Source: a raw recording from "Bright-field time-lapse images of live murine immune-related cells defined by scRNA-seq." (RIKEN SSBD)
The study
The depositors filmed single live mouse cells, then isolated each with an automated cell picker and profiled it by single-cell RNA sequencing, which gave its type. One set covers three cell lines (T cell, leukemia, hematopoietic progenitor), apparently imaged as a mixture (inferred from the file name); another covers primary blood mononuclear cells.

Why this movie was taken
It is one of many recordings linking a cell's label-free appearance to its sequenced type, and was not chosen for any event. This cell was assigned to the leukemia line. Greyscale bright field, one focal plane, 20x objective; there is no reporter, and brightness is optical contrast that depends on focus. 30 frames, 1 min apart, 0 to 29 min, none dropped or averaged. The field is 32 x 32 µm, enlarged 4x from 100 x 100 px (0.08 µm per pixel as shown; true sampling 0.32 µm), with fixed contrast. The crop appears re-centred on the cell in each frame, so travel across the dish cannot be read. No treatment is recorded; medium, temperature and substrate are unknown.

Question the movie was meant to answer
What do the outline, size and internal texture of one leukemia-line cell look like over 29 minutes, and do they change?

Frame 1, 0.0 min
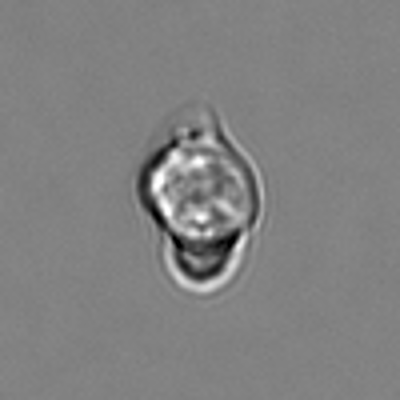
This is one live mouse leukemia-line cell, a blood-lineage cell whose large nucleus normally fills most of the body, leaving a thin rim of cytoplasm. Beneath its membrane lies an actin-myosin cortex that sets its shape. Where myosin squeezes and the membrane detaches from the cortex, cytoplasm can push out as a smooth bleb; where actin polymerises against the membrane, a thin sheet spreads instead. In other leukocytes, these processes, with a contractile rear (the uropod), drive amoeboid crawling. With no treatment recorded, the movie follows the cell's spontaneous shape and texture before sequencing. Contrast comes from refraction, so molecules cannot be identified.

The cell is already out of round and polarised. Its granular body, about 9 to 10 µm across, probably holds the nucleus surrounded by organelles, though no nuclear boundary is certain. One pole carries a smooth, rounded lobe about 6 µm wide, with little granular content, as expected of a bleb or blunt pseudopod. The opposite pole tapers into a faint, thin extension with a small granule at its base, perhaps a lamella or a trailing tail. Which end leads cannot be decided from one frame. The intact outline and textured interior suggest a living cell, but early apoptotic blebbing remains possible until the lobe's behaviour is seen.

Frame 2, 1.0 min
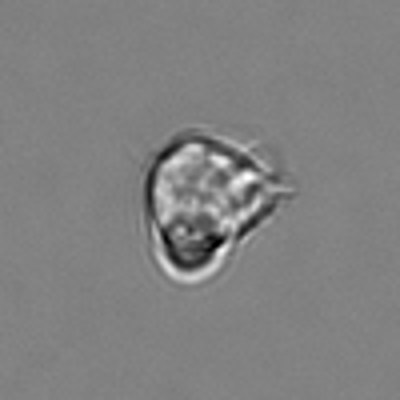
The cell has remodelled its outline and shifted its body within a minute, as an active cortex would allow. The faint extension opposite the lobe has gone, and that side is now rounded. A flank about a quarter-turn away has drawn into a blunt corner with nearly straight edges, ending in a spike about 2 µm long, with a shorter spike nearby. These could be filopodia or retraction fibres under tension from a small adhesion. One minute is too coarse to tell whether the old extension swung round or withdrew as a new one formed.

Travel can be read against the background texture, which stays fixed while the view follows the cell. The body has moved about 2 µm, toward the side between the lobe and the new corner, while the lobe's tip has stayed within about 0.5 µm of its place. The lobe's neck is less pinched on one side, and a few granules now lie at its base, so the body is probably advancing into the lobe rather than reeling it in. In other cells, isolated blebs expand in 10 to 30 s and retract over 1 to 2 min [PMC4632591], so persistence slightly favours a stable pseudopod. The single lobe and intact, textured body make apoptotic blebbing less likely, without excluding it.

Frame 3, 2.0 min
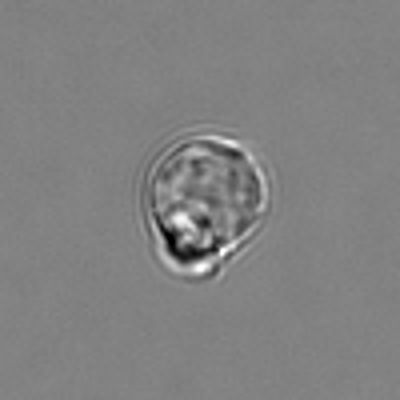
The cell has withdrawn its pointed flank and is rounding up, as expected when a small adhesion lets go and cortical tension pulls the membrane in. Both spikes are gone and the blunt corner is now a smooth arc, leaving a body about 10 µm across. Such quick loss fits retraction fibres or short filopodia, but does not separate them.

The body is filling the smooth lobe: the neck has nearly vanished, and strongly refracting granules now occupy much of what was clear cytoplasm. Relative to the fixed background, the lobe's tip has kept its place to within about 1 µm since the start, while the opposite edge has moved toward it. The lobe is therefore not being drawn back into a stationary body, as a retracting bleb would be. A pseudopod, perhaps held lightly to the dish while the body follows, fits better. A nearly straight edge still links it to the former corner, perhaps a taut stretch of cortex.

The rest of the interior looks smoother, but the rim contrast has also reversed along much of the body, so a change in cell height or focus could explain this. Nothing suggests fragmentation.

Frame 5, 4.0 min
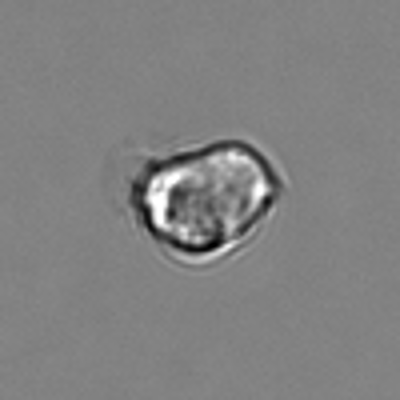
The cell has merged its lobe and body into a single elongated compartment, by moving the body into the lobe. By 3 min the neck had gone and the cell was a smooth oval; by 4 min it measures about 12 by 8 to 9 µm, with a broad pole and a pointed one. Against the fixed background, the edge opposite the former lobe advanced about 2 µm from 2 to 4 min, while the lobe's own edge stayed within about 0.5 µm. The lobe vanished because cytoplasm and membrane flowed up to it, not because it was pulled back, so it behaved like a short-lived leading pseudopod.

The pointed pole probably descends from the small corner that appeared opposite the former lobe at 3 min, and may be a local attachment or a contracting tail. Beyond the broad pole lies a faint veil about 2 µm wide, possibly a new lamella. The body shifted only about 1 µm in these two minutes, and across this new axis rather than along it, so the axis does not yet mark a front and rear. The axis has also turned, through whole-cell rotation or remodelling.

The stronger rim and pale zone inside the broad pole could reflect a taller cell or a focus shift, so they do not prove organelle movement.

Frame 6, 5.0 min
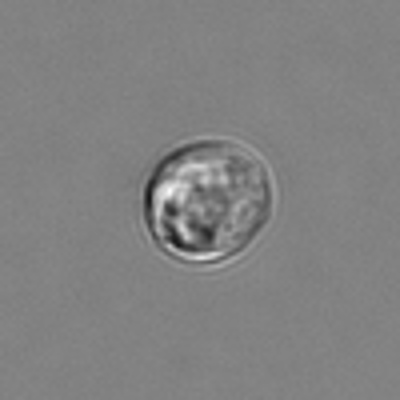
The cell has given up its elongated axis and rounded up within a minute, as a cortex under fairly even tension would make it do once its protrusions and any attachments are released. The pointed pole and the veil beyond the broad pole are both gone, leaving a nearly circular body about 10 µm across. A short flattened flank beside the former point may be the last part still relaxing or lightly held. The veil was therefore not a lasting lamella, and the suggested front-rear axis was transient. Projected area is about the same as before, so redistribution of the existing contents explains the change without swelling, although an elongated cell tipping end-on could look similar.

Coarse, strongly refracting structures lie toward one side, perhaps clustered organelles beside an eccentric nucleus, with finer texture opposite. The weaker rim suggests altered focus or height, so their apparent sharpening need not mean movement. The smooth, unfragmented outline argues further against apoptotic blebbing.

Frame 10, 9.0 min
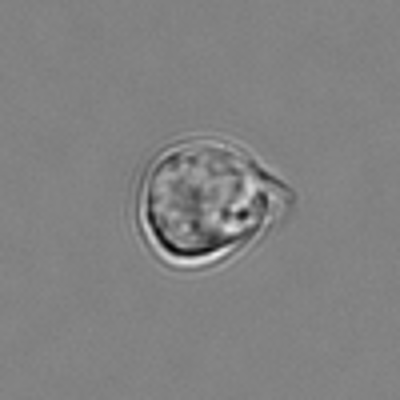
The cell breaks its rounded symmetry again, building ruffles first on one side and then on the other, and each time shifting a little toward them. At 6 min it is still nearly round, with a faint ruffle on one flank; against the fixed background it has moved about 1.7 µm toward that flank since 5 min. By 7 min an uneven fringe caps the opposite flank while the far edge stays put, through either new protrusion or whole-cell rotation. By 8 min that side has grown into a broad lobe reaching about 5 µm beyond the granular body, with spiky corners and a folded edge, and the trailing edge has followed by about 1 µm. This suggests actin-driven ruffling at a leading side more than the smooth inflation of a bleb.

A pale ring about 3 µm across within the lobe could be a vacuole, a macropinosome or a curled membrane fold; it is no longer recognisable at 9 min. The lobe has by then shrunk to a tapered pole with a thin extension about 2 µm long, probably as cortical tension reels membrane in, and the body has stopped moving. Coarse granules now lie beside this pole, perhaps carried in by cytoplasmic flow. The side has stayed polarised for three frames, but it led the cell for only about a minute.

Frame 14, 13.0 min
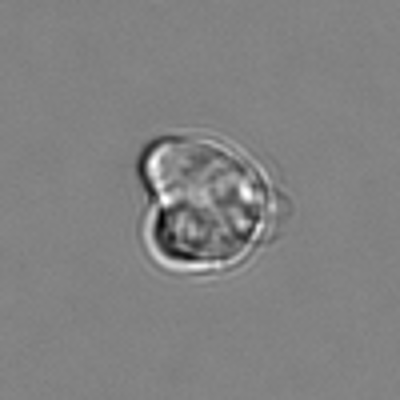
The cell keeps switching which part of its cortex protrudes, so the polarity it held up to 9 min does not settle into a stable front and rear. At 10 min the tapered pole persists while a second spike, about 3 µm long, rises from another flank, probably a filopodium or a retraction fibre. By 11 min that spike has gone and the side near the old pole is a crumpled, ruffled patch with a short spike, as competing actin protrusion and myosin contraction could produce. At 12 min a cone-shaped pole with granules or small vesicles beneath its tip points elsewhere, through new growth or whole-cell rotation.

By 13 min the cone is gone and a one-sided cleft sets off a smooth lobe about 5 µm wide, with a faint veil on the opposite side. The lobe is probably a bleb or blunt pseudopod bounded by a contracted cortex. Its reversed rim contrast suggests it lies at a different height. A cleft on one side only, formed within a minute, is weak evidence for cytokinesis.

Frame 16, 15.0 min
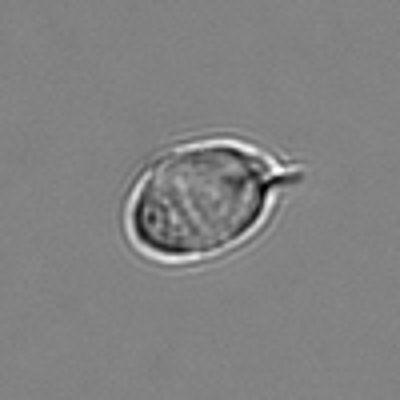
The cell resolves its cleft, draws the opposite side into a narrow stalk and starts moving toward it, forming its clearest two-ended shape so far. At 14 min the smooth lobe has broadened to about 6 to 7 µm and the cleft is only a shallow notch; by 15 min both have merged into a smooth oval body about 12 by 8 to 9 µm. This opening counts against cytokinesis, and the lobe merged within a couple of minutes, like the first one.

Where the faint veil lay at 13 min, a tapered, granular fringe appears at 14 min and a distinct stalk about 3 µm long at 15 min. Between these frames the body moves nearly 2 µm toward the stalk, and its blunt edge follows. The stalk is therefore on the leading side, not a trailing tail. It could be a ruffle gathered into a narrow process, or a taut fibre attached ahead of the cell; molecules cannot tell us here. The blunt pole is the rear for now.

Small granules lie in the blunt pole, and a pale oblique line crosses the body, perhaps a nuclear edge or membrane fold. The rim has changed from patchy to nearly uniform and the projected area has risen by about a tenth, so the cell may be settling flatter against the dish, although a focus shift would look similar.

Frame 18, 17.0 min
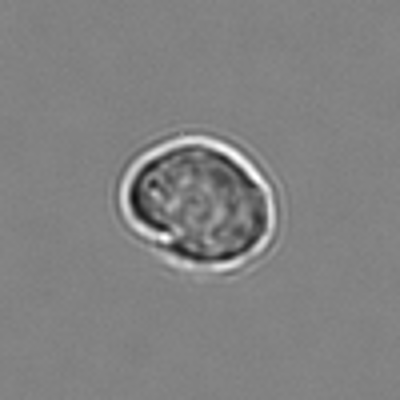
The cell keeps moving toward its protruding side while the stalk turns into a crumpled tuft, which it then absorbs. At 16 min the stalk has given way to a ragged, granular patch about 4 µm across on a nearby flank, beside a smooth, taut body; the body has advanced almost 2 µm toward the stalk's side. By 17 min the tuft is gone, the body is a rounded oval about 11 by 9 µm, and it has moved a further 1.6 µm, now turned toward the side that bore the tuft. Because the cell advances toward this membrane, the tuft is best read as a ruffle at the leading side, new or gathered from the stalk, rather than recoil of a contracting tail. No separate fragment remains in view, which favours reabsorption over shedding.

A small step now breaks the flank next to the blunt, trailing pole, perhaps a cortical fold or the start of another lobe. A dark granule near that pole resembles one seen at 15 min. If it is the same, the cell has turned only modestly, making the step more likely a new site than the old stalk carried round. The rim is now uniform around almost the whole outline and the projected area has risen slightly again, which fits continued flattening or an altered focus.

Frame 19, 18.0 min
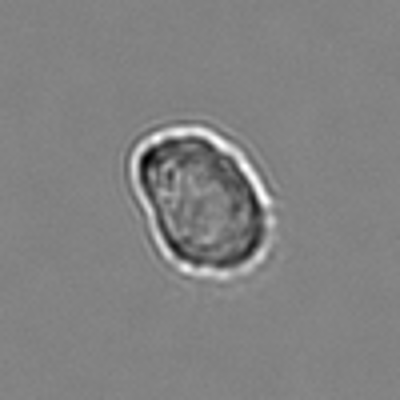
The cell makes its largest single advance so far, about 3 µm in a minute, and stretches as its front outruns its rear. It now measures about 12 by 8 µm with a shallow waist. Against the fixed background, the leading side moved nearly 4 µm and the trailing side a little over 2 µm, away from the blunt pole. Protrusion in front with slower release at the back would lengthen the cell in this way; cortical tightening around the flanks may add the waist. The sharp step of 17 min has eased into a gentle inward curve, with a fainter dip on the opposite flank. The step therefore probably marked the base of a broad lobe, and it did not deepen into a cleft. So shallow a waist is weak evidence for cytokinesis.

A dark granule, probably the same one, remains near the blunt pole, which favours modest turning plus remodelling over a large rotation. The opposite pole has a beaded edge, a small knob and a faint outer haze, and since the cell is advancing on that side, these are probably small ruffles being made rather than membrane being withdrawn. The interior looks finer around a paler centre, possibly the nucleus, although altered focus could also explain this.

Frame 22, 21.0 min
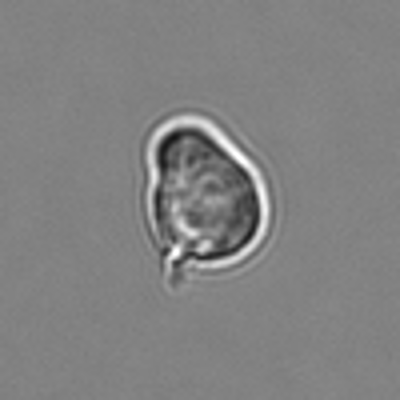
The cell turns its leading pole, opposite the blunt end, into a ruffled protrusion, then gathers it into a narrow stalk. At 19 min a granular tuft about 3 µm across erupts on one side of that pole, near the small knob seen at 18 min, which now looks like its beginning. By 20 min crumpled membrane spans most of the pole, about 7 µm wide, and the front edge has gained about 2 µm since 18 min. By 21 min only a stalk about 3 µm long remains at the other side, beside a smooth edge that has fallen back more than 1 µm. Actin-driven ruffling followed by myosin contraction would fit, much like the fringe-to-stalk sequence of 13 to 15 min.

The cell nets only about 1 µm of forward movement over these three minutes, so most of this ruffling is not converted into travel, perhaps because the new membrane fails to grip. The blunt pole and shallow waist barely move, so ruffling probably shifted along the cortex without much whole-cell rotation. The waist has not deepened, further weakening cytokinesis. Since the cell has been advancing toward the ruffled pole, the blunt pole is the better candidate for a uropod-like rear. A highly refracting curved band near the stalk could be a membrane fold or nuclear edge.

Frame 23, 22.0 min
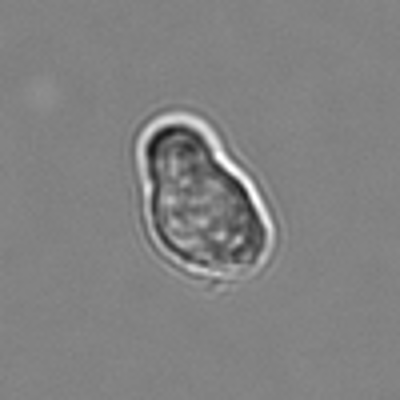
The cell absorbs most of its stalk and lengthens into a pear shape as its main body moves forward, leaving a lobe behind. The body is now about 12 to 13 by 8 µm. The front edge has gained about 1 µm while the tip of the blunt pole has hardly moved. The blunt pole has narrowed into a rounded lobe about 5 µm wide, set off by a new inward bend on the flank that was nearly straight at 21 min and the older dip opposite. The lobe therefore forms by being left behind, perhaps with cortical tension narrowing its base, rather than by pushing out. It contains granular texture, unlike the clear lobe at the start. In other lymphoid cells, including leukemic B cells, vesicles gather in the trailing uropod [PMC9763939], so a uropod-like rear fits, though no marker confirms it.

At the leading pole only a faint tag about 1 µm long remains, possibly the last of the stalk, with refracting granules gathered nearby. The curved band has gone, which favours a membrane fold over a nuclear edge, though focus could also hide it. The waist has now deepened, but it remains broad and the two sides unequal, so cytokinesis is still poorly supported.

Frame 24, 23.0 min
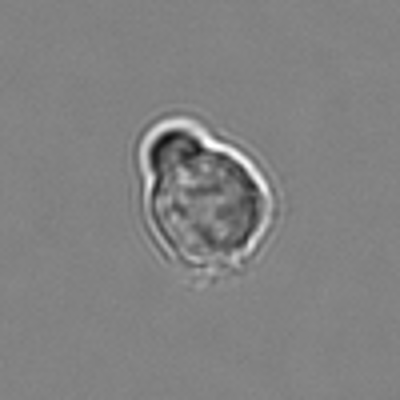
The cell rounds up its main body while keeping a small lobe at the trailing, blunt pole. The body is now about 9 µm across, and the lobe has become a cap about 4 to 5 µm wide. The front edge has slipped back a little under 1 µm and the lobe's tip has come forward only about 0.3 µm, so the cell shortens mostly from the front, probably as cortical tension gathers the contents into a sphere. The lobe's base is sharply indented on one flank, with only a mild dip opposite. It has lost most of the granular texture it had at 22 min, so the granules probably moved into the body, although a lobe at a different height could also look smoother. A dark curved band at the cleft may be folded cortex. This small, lopsided lobe suits a necked rear better than cytokinesis.

At the leading pole, the faint tag has been replaced by a ragged, granular fringe about 4 µm wide that interrupts the smooth rim. The tag may therefore have been the start of new ruffling rather than the last of the stalk. Ruffling has returned to the pole that was active from 19 to 21 min, so the axis has persisted, even though the cell makes no forward progress in this minute.

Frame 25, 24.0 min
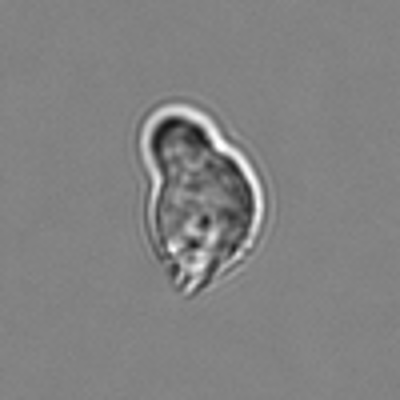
The cell stretches to about 14 to 15 by 8 µm, its longest shape so far, by pushing its leading end forward while its trailing lobe stays in place. Against the fixed background, the front edge gains about 2 µm and the body about 1 µm, but the lobe's tip moves only about 0.2 µm, and forward. The lobe looks longer because the body has pulled away from it, not because it has extended. It is now about 5 to 6 µm wide, its sharp cleft has opened into a gentler bend, and fine granular texture again reaches its base, so cytoplasm passes freely between lobe and body. This reopening argues against cytokinesis.

At the leading pole, the ragged fringe has become a pleated cone about 3 to 4 µm long, with lengthwise streaks that are probably membrane folds drawn together. Strongly refracting granules or vesicles crowd its base, perhaps swept forward with the cytoplasm, though a height change could also sharpen them. The ruffle-to-cone sequence repeats at the same pole, and the cell advances toward it, so this pole is the front. The blunt lobe is the rear and resembles the uropod of migrating lymphocytes, whose actin-rich lamellipodium leads and uropod trails [PMC2808253].

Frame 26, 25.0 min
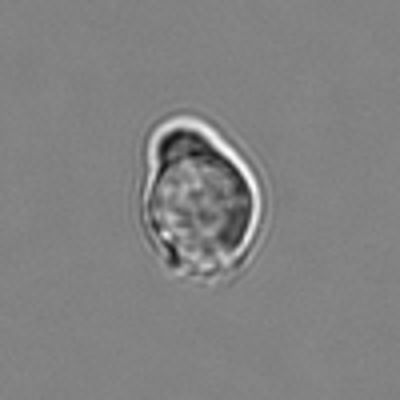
The cell shortens to about 12 to 13 by 8 to 9 µm because its leading end falls back; its trailing lobe stays where it was. The front edge retreats nearly 2 µm and the body slips back about 0.7 µm, while the lobe's tip does not measurably move. The new front membrane was probably not gripping the dish, so cortical tension reeled it in. The pleated cone has collapsed into a low, scalloped edge about 5 µm wide, with a dark fold at one corner beside a refracting granule that seems to persist from 24 min. The other granules at the cone's base are less conspicuous, through dispersal or altered focus.

The blunt lobe now shows as a cap about 2 µm deep, and one flank's bend has straightened while the other keeps its notch. With its tip stationary, the cap is shallower because the rounded body has moved back toward it. A dark arc separates this smoother cap from the granular body, much as at 23 min. Folded cortex was then only one possibility: the arc could also be the edge of the nucleus or of a cortical layer across the lobe's base. Most of the forward gain of 24 min was thus lost, although the axis persists.

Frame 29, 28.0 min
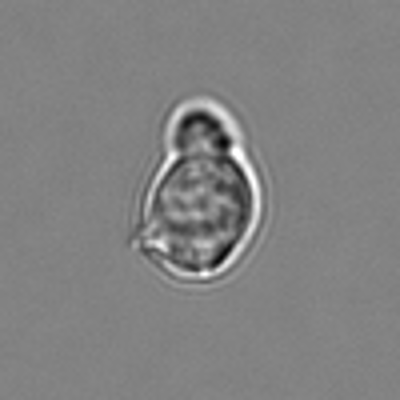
The cell repeats its ruffle-to-stalk cycle at the leading pole and this time turns it into travel, advancing about 3.5 to 4 µm from 25 to 28 min. At 26 min a thin, straight-edged sheet about 12 µm wide spans that pole and projects beyond both flanks, the broadest membrane extension so far. It is probably an actin-driven lamella or ruffle seen edge-on. By 27 min only a forked stalk about 3 µm long remains, as contraction gathering the membrane could produce; with it the cell is about 16 µm long, longer than at 24 min. By 28 min the leading edge has advanced to about the level of the stalk's tip and is smooth, and a small tuft sits on the adjoining flank, through sideways shift or new ruffling.

The blunt lobe is towed along behind, its tip following by about 2 µm. Granular texture runs into it at 26 and 27 min. At 28 min the lobe, about 4 to 5 µm deep, is pinched on both flanks, with a fine line across its base, just as the body makes its largest step of this interval. This resembles a contractile ring more than earlier clefts did, but the parts are very unequal and previous necks reopened. A uropod-like rear lagging behind a fast-moving body is likelier than cytokinesis.

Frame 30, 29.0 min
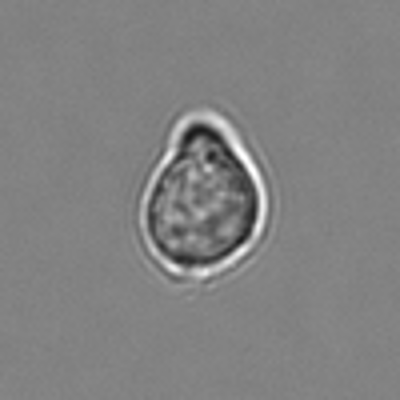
The cell pauses and its rear catches up: the neck reopens as the trailing lobe is drawn into the body. The body has hardly moved since 28 min, while the lobe's tip has come forward nearly 1 µm, as contraction at the back of a crawling leukocyte would do. The cleft has eased to a shallow bend on one flank and nearly straightened on the other, and the line across the lobe's base is gone. This reversal argues strongly against the ring-like neck at 28 min being cytokinesis. The cell is now a pear about 12 by 9 µm. A dark granule near the former neck may be the one at the lobe's edge a minute earlier, carried inward.

The flank tuft has been absorbed, leaving a smooth edge, while faint marks just beyond the leading pole could be a thin new ruffle or the last of the folded membrane. Over 29 minutes the cell travelled a net 13 µm or so, about 10 µm of it after 14 min, toward whichever side was ruffling and, from about 18 min, with the blunt lobe behind. It did not visibly divide or fragment. Its projected area has been 15 to 20% larger since about 16 min, but the rim became uniform at the same time, so flattening or focus explains this as well as swelling would.

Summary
A leukemia-line cell sets its shape and moves by balancing actin-driven protrusion against actin-myosin cortical tension; this movie shows shapes and travel, and the molecular causes are inferred from other leukocytes. The view follows the cell, but the background texture is fixed, so travel can be measured: about 13 µm net in 29 min. At 0 to 5 min the body moved about 4 µm, filling a smooth lobe whose tip stayed nearly in place, and became round. From 5 to 14 min ruffles, spikes and a second lobe appeared at changing sites, and the cell shifted back and forth with almost no net travel. From 15 min it moved steadily enough to cover about 10 µm, first toward a narrow stalk (15 to 16 min), then with its largest step at 17 to 18 min (about 3 µm). From 18 min it kept one axis: the leading pole ruffled and drew into stalks or cones (19 to 21, 23 to 24, 26 to 27 min), while a blunt, often necked lobe trailed. With its stalk the cell was longest at 27 min, about 16 µm. A ring-like neck at 28 min reopened by 29 min. It did not visibly divide or fragment.

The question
The movie answers this largely for outline, partly for size and weakly for texture. The outline changes within single minutes, from lobed (0 min) to round (5 min), oval (17 min), lobed and fringed (23 min) and pear-shaped (29 min). The body is usually 9 to 10 µm across when round and 12 to 15 by 8 to 9 µm when elongated. Projected area rises by 15 to 20% between 14 and 16 min and stays higher, but the rim turns from patchy to uniformly bright at the same time, so flattening or focus may explain it; height and volume are unknown. The interior stays granular, with stronger contrast before 15 min than after, for which the same caution holds. One cell cannot define the line: of three others in the dataset, one stayed round, larger and nearly still, one remodelled with little net travel, and one crawled at about 7 µm per minute for 18 min.

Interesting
1. The ruffling pole leads. It repeatedly turned from ruffle to narrow stalk, but gained little ground at 19 to 21 min, lost most of its 24 min gain at 25 min, and advanced 3 to 4 µm at 25 to 28 min. The direction is well supported, and the fast crawler also moved ruffled pole first. Whether grip on the dish decides success is a guess. Imaging F-actin, myosin and adhesions every few seconds, with ROCK or Arp2/3 inhibitors, would test it.

2. The blunt lobe trails and resembles a uropod. Its tip stayed put or crept forward while the body moved away and back, so it seemed to extend and shorten; its neck tightened and reopened, sometimes with a line across its base (23, 25, 28 min). Leukemic B cells carry vesicles in such a rear [PMC9763939]. The line could be nucleus or cortex. Uropod, DNA and actin labels in three dimensions would decide, and DNA would also check for mitosis.

3. Around 15 min the cell switched from shuffling in place to travelling, with a uniform rim and larger area. It may have flattened and gained attachment; a focus change at the same moment cannot be excluded. The fast crawler's rim became patchy when it slowed, which supports attachment, with moderate confidence. Adhesion imaging with focus stacks, and non-adhesive dishes, across many cells, would test this.

